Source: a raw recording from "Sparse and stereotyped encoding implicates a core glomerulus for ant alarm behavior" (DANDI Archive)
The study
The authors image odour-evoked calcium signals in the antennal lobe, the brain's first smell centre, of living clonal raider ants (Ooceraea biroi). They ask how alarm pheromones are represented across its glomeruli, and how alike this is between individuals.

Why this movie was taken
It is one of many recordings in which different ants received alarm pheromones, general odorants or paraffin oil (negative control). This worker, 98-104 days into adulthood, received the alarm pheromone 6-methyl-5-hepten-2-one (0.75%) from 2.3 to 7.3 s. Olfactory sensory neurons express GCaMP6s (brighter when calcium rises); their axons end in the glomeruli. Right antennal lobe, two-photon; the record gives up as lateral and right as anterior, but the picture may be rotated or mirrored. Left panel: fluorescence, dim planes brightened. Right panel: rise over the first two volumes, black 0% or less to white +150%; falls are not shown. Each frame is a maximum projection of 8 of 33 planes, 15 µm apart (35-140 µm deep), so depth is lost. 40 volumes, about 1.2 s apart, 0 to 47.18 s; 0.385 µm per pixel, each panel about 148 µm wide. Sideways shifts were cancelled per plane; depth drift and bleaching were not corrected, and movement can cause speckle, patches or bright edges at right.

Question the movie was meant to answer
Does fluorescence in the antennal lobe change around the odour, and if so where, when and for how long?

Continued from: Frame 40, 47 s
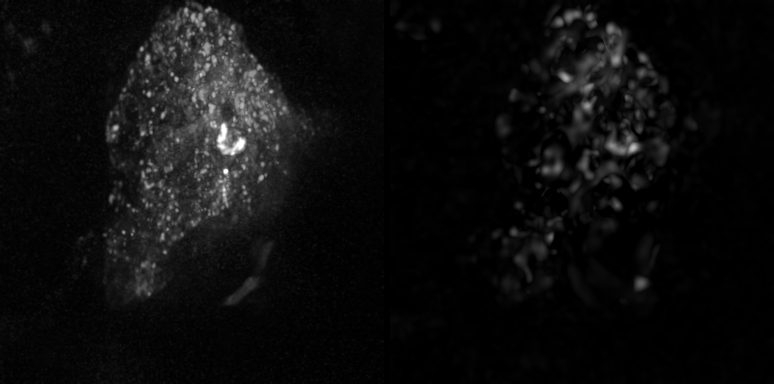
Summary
The antennal lobe receives olfactory sensory axons, whose terminals load with calcium when their receptors drive firing; GCaMP6s reports this input. Two processes overlap here. First, the tissue moves. From about 2.4 s, at odour onset, small rises appear across nearly the whole lobe, too scattered for input from a few receptor types. At 17 and 27 s most of this mosaic vanishes within one volume as the resting puncta return to a baseline-like pattern, then comes back; a partial return follows at 41 s, and the lower border slides until the end. Most rises are therefore displacement. Second, one U- or ring-shaped cluster of terminals, probably a single glomerulus, brightens slowly from about 8 s, just after the odour, levels off near 20 s and stays bright to 47 s. Movement changes its outline, but at 17 and 27 s, when the lobe is nearly realigned, it still stands out about 30% more than at baseline, while the rest of the lobe has dimmed slightly. Its axons probably hold raised calcium for some 40 s after the odour.

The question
Yes, with limits. Fluorescence changes across most of the lobe from about 2.4 s, but nearly all of that is tissue movement, including the central rise at 6 s, which is lost at 27 s. The change best linked to the odour is the one glomerulus: onset around odour offset, about ten seconds of climb, then a plateau to the end. The link rests on more than this trial. Another worker given the same pheromone, whose lobe stayed much steadier, shows a ring in a similar place with almost the same slow, lasting rise; a second trial of this ant shows a later, more step-like rise there, and one paraffin oil control shows no comparable lasting rise. So few trials do not prove that the pheromone caused it. The steadier ant also has a weaker focal rise within about two seconds of odour onset; movement could hide such a prompt response here. Falls in fluorescence are not shown, and only two volumes precede the odour.

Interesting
First, the glomerulus answers late and outlasts the odour several-fold. In fruit flies, receptor neuron axons can also respond at odour offset or stay active beyond it (PMC5960692). Odour lingering on the antenna, persistent receptor activity, slow calcium clearance or spontaneous firing could all contribute. That the rise is real calcium is fairly certain, its cause is not; repeated odour and paraffin oil trials with a longer baseline, and recordings from the antenna, would separate them.

Second, a small group of terminals near the lobe's opposite side brightens from about 23 s, survives the realignment at 27 s and fades by about 33 s, after a neighbouring patch rose at about 15 s. This may be late or spontaneous calcium; confidence is low to moderate, and a calcium-insensitive red marker would test it.

Third, the lobe returns toward baseline at 17, 27 and, partly, 41 s, and an elongated structure outside it bends partly independently. Recurrent muscle contraction or haemolymph pumping could do this. That the tissue moves is fairly certain, but the cause, any rhythm and the structure's identity (trachea, muscle or nerve) are guesses; filming the muscles and heart alongside, and staining, would test them.

